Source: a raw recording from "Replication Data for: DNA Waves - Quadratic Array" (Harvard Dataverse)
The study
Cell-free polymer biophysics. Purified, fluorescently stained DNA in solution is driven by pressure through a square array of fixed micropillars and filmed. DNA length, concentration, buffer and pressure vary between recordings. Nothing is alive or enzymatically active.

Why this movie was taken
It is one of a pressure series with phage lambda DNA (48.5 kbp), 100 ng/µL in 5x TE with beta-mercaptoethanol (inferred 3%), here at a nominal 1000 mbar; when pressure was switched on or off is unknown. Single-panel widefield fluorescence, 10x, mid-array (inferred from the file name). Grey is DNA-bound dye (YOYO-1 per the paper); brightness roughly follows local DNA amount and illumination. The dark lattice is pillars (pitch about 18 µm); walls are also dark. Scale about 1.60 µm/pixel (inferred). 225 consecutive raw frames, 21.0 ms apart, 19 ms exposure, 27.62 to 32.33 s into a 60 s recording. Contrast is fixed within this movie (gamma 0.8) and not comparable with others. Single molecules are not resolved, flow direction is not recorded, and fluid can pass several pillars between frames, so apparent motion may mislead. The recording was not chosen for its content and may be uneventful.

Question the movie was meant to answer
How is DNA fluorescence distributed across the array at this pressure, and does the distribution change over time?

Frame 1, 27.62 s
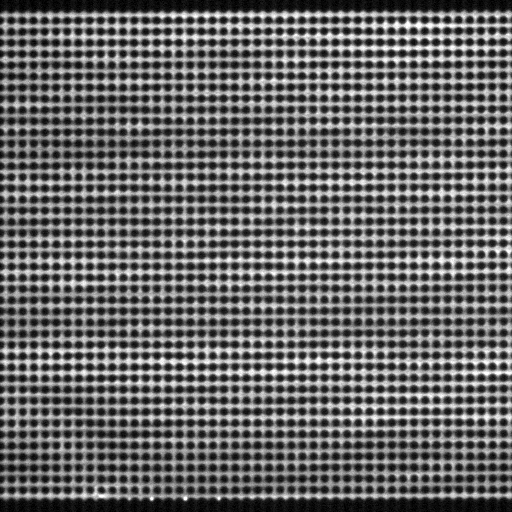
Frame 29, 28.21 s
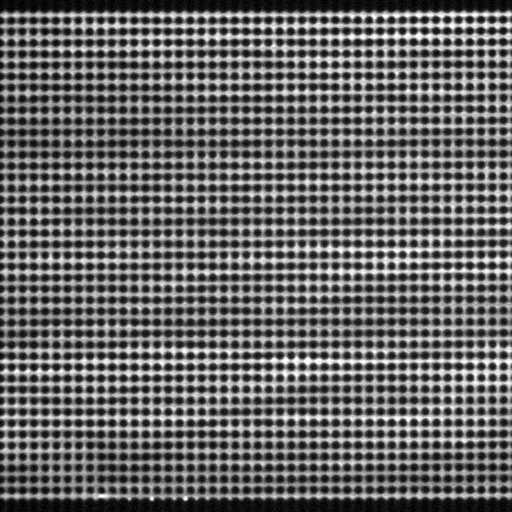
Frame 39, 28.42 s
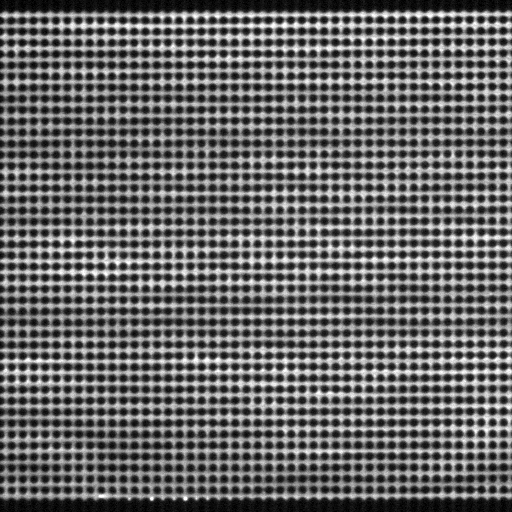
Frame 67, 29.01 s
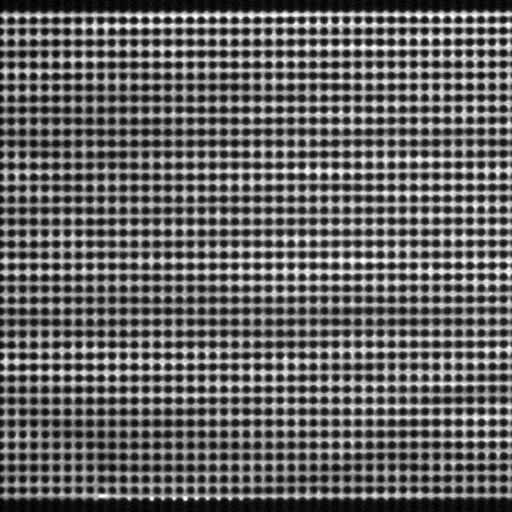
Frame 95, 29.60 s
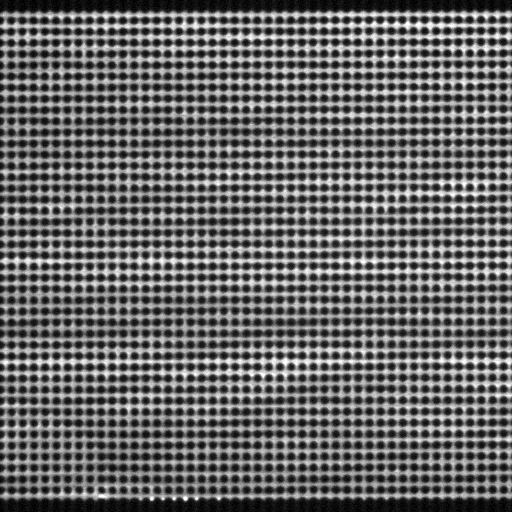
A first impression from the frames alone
DNA signal in the sheltered gaps pulses as a wave running upstream against a flow about ten times faster. Seen across the frames and followed in the notes: gap signal rises and falls by about a fifth in pulses 14 to 15 pitches apart. The pulses creep upstream at about 0.7 mm/s while lane DNA moves the other way at about 9 to 10 mm/s. Passive DNA cannot be carried upstream, and diffusion is far too slow. Inference: each gap's loading or emptying changes the gap upstream through elastic stress, so the pattern is an upstream wave of gap states, only loosely linked between rows. The main rival is stroboscopic aliasing: the same picture would arise from pulses moving forward about 13.7 pitches per frame. That is faster than the measured lane speed. The 19 ms exposure would also blur a 14.5-pitch pattern at that speed to roughly one sixth of its contrast, so a visible modulation of a fifth would need an implausibly large true one. Aliasing is therefore unlikely but has not been tested directly. The signal could also partly report DNA orientation or stretch through dye alignment, rather than DNA amount.

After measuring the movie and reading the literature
Staggered DNA ripple drifts upstream between pillar lanes
When DNA solution is pushed through a square forest of pillars, in three of five recordings a faint ripple whose crests drift against the flow runs through both the lanes and the sheltered gaps, and where neighbouring lanes can be compared they are bright and dark in turn.

No recording at a second native frame rate, with reversed flow, or with polarised light at the same pressure was available, so the cause is untested and the direction rests on indirect tests.

DNA solution pushed through a pillar lattice runs in open lanes, while DNA in the sheltered gaps lags. The first reader saw gap brightness pulses creeping against the flow. They are there. At 1000 mbar the gap spectrum peaks at -0.74 mm/s, 11 times its downstream mirror, while lane DNA goes the other way at about 9 mm/s. Thirty-six of 42 gap rows show it; the exceptions lie beside the spotted wall. Lanes carry the drift too (32 of 42).

The structure differs from the report. The 14-15 pitch wave is clearest in the lanes, and adjacent lanes are in antiphase: 33 of 41 pairs above null, none in phase. Gaps also carry a component at half the spacing and twice the frequency, locked to the squared difference of the flanking lanes in 38 of 41 rows, though it is the stronger component in only 29 of 42. A gap thus responds whichever flanking lane is brighter. I infer sideways switching of DNA with gap loading, as the same group describes.

Upstream drift repeats at 422 and 522 mbar (lanes 42 and 39 of 42) and is absent at 66 mbar (0 of 42). Pair-averaging the faster movies, as the 66 mbar file was, leaves it intact. At 2000 mbar lanes lose it (9 of 42) although antiphase and locking persist, so staggering does not by itself imply upstream drift.

Aliasing is the serious rival. A rigid forward pattern would smear in frequency; at 422 mbar the peak is as narrow as a synthetic upstream wave. At 522 and 1000 mbar an extremely coherent aliased pattern would pass that test. But direct frequencies rise with lane speed where aliased ones would fall, and at 422 mbar an aliased pattern would outrun the lanes more than twofold. I put aliasing at 6%.

The proposed cause, gaps signalling upstream by elastic stress, is not established. Crests go upstream, but amplitude stays put or drifts downstream. Those estimates are near resolution. Brightness could partly report DNA orientation.

The source paper could not be opened. The nearest paper opened, PMC10893274, reports gap loading cycles, left/right switching and downstream shedding cascades, and cites an upstream elastic wave at a cylinder. In the passages read it does not report upstream drift along lanes, antiphase neighbours or the doubled gap component. Because the unread source paper concerns cyclic patterns, novelty is provisional.

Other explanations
1. Stroboscopic aliasing of a forward pattern: about 6%. For: 21 ms frames, fast lanes; with a wavenumber spread of only 0.001 cycles/pitch an aliased pattern gives widths 0.031 (522) and 0.039 (1000), close to the observed 0.027 and 0.043. Against: at 422 the same case gives 0.051 against 0.023 observed; spreads of 0.003 or more give 0.059-0.34 overall; so narrow a spread implies order across roughly 1000 pitches, longer than the 8 mm arrays of the sister paper (inference). Alias frequency would fall (46 to 44 Hz) as lanes speed up 2.2x, and at 422 it would need 10.9 pitches/frame, over twice the lane speed. The reader's exposure-blur argument alone is not decisive.
2. Spatial aliasing by sampling once per pitch: about 1%; half-pitch phase 37-54 deg, not about -167.
3. Elastic-stress upstream signalling (reader): about 15%. For: upstream phase. Against: no upstream packet motion seen.
4. Kinematic phase pattern or backward-type wave: about 60%, favoured but untested.
5. Orientation or stretch rather than DNA amount: open.
6. Lane light bleeding into gaps: can explain gap signal at the fundamental, including part of its upstream drift and the top-bottom asymmetry. A linear bleed cannot generate the doubled component; display saturation is too rare (0.1%) to be likely.
7. Projection or averaging: widefield sums about 11 um of depth, so depth structure is lost but an upstream slope is not made (inference). Excerpting to 4.7 s limits frequency resolution only.

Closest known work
Nearest opened: PMC10893274 (passages read), same group, 400 ug/mL lambda DNA. Same: similar quadratic array, left/right switching, periodic loading and shedding in the two vortices of each pillar gap, frequency rising with flow, synchronisation; speculates on counter-propagating waves. Differs: higher concentration; kymographs perpendicular to the array axis; sparse-array shedding cascades DOWNSTREAM. Left as new against it: upstream phase drift along the lanes, adjacent-lane antiphase, gap response locked at twice the lane frequency.
PMC10603618 (passages read): triangular pillars, vortex pairs, about 1 Hz waves; no upstream drift in passages read.
PMC6368571 (passages read): elastic Alfven waves between two obstacles in dilute polymer; not a lattice.
Qin et al. 2019 J Fluid Mech (not opened; via PMC10893274): elastic wave propagating upstream of a cylinder. Closest in direction.
De et al. 2017 'Lane change in flows through pillared microchannels' (not opened; title only): possibly related switching.
PMC9852286 (not opened; abstract only): elastic-wave speed scaling in channel flow.

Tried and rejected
Measurements that went against the reading:
- Broad-band lane counts at 422 and 522 mbar were only 19/42 upstream, because fast downstream lane structure shares the band; narrow band gives 42 and 39.
- The doubled gap component is stronger than the fundamental in only 19/42, 11/42 and 29/42 rows at 422, 522, 1000 mbar, so 'gaps pulse twice per cycle' is narrowed to 'carry a locked doubled component'.
- Linear gap-to-lane coherence is weak: 0.07-0.15 at 422 and 522, 0.30-0.43 at 1000.
- Antiphase exceeds null in only 16/41 pairs at 422.
- Antiphase and locking persist at 2000 mbar without lane upstream drift, so they do not imply it.
- Gap ridge slopes are inconsistent: -0.21 and confidence interval spanning zero at 422.
Methods dropped: wrapped-ridge lane speed (wrong at 1000 and 2000 mbar); ridge slope and envelope drift as an aliasing test; frame decimation (uninformative); top-bottom gap asymmetry (blur). Searches for upstream waves and pore switching in arrays found no direct match.

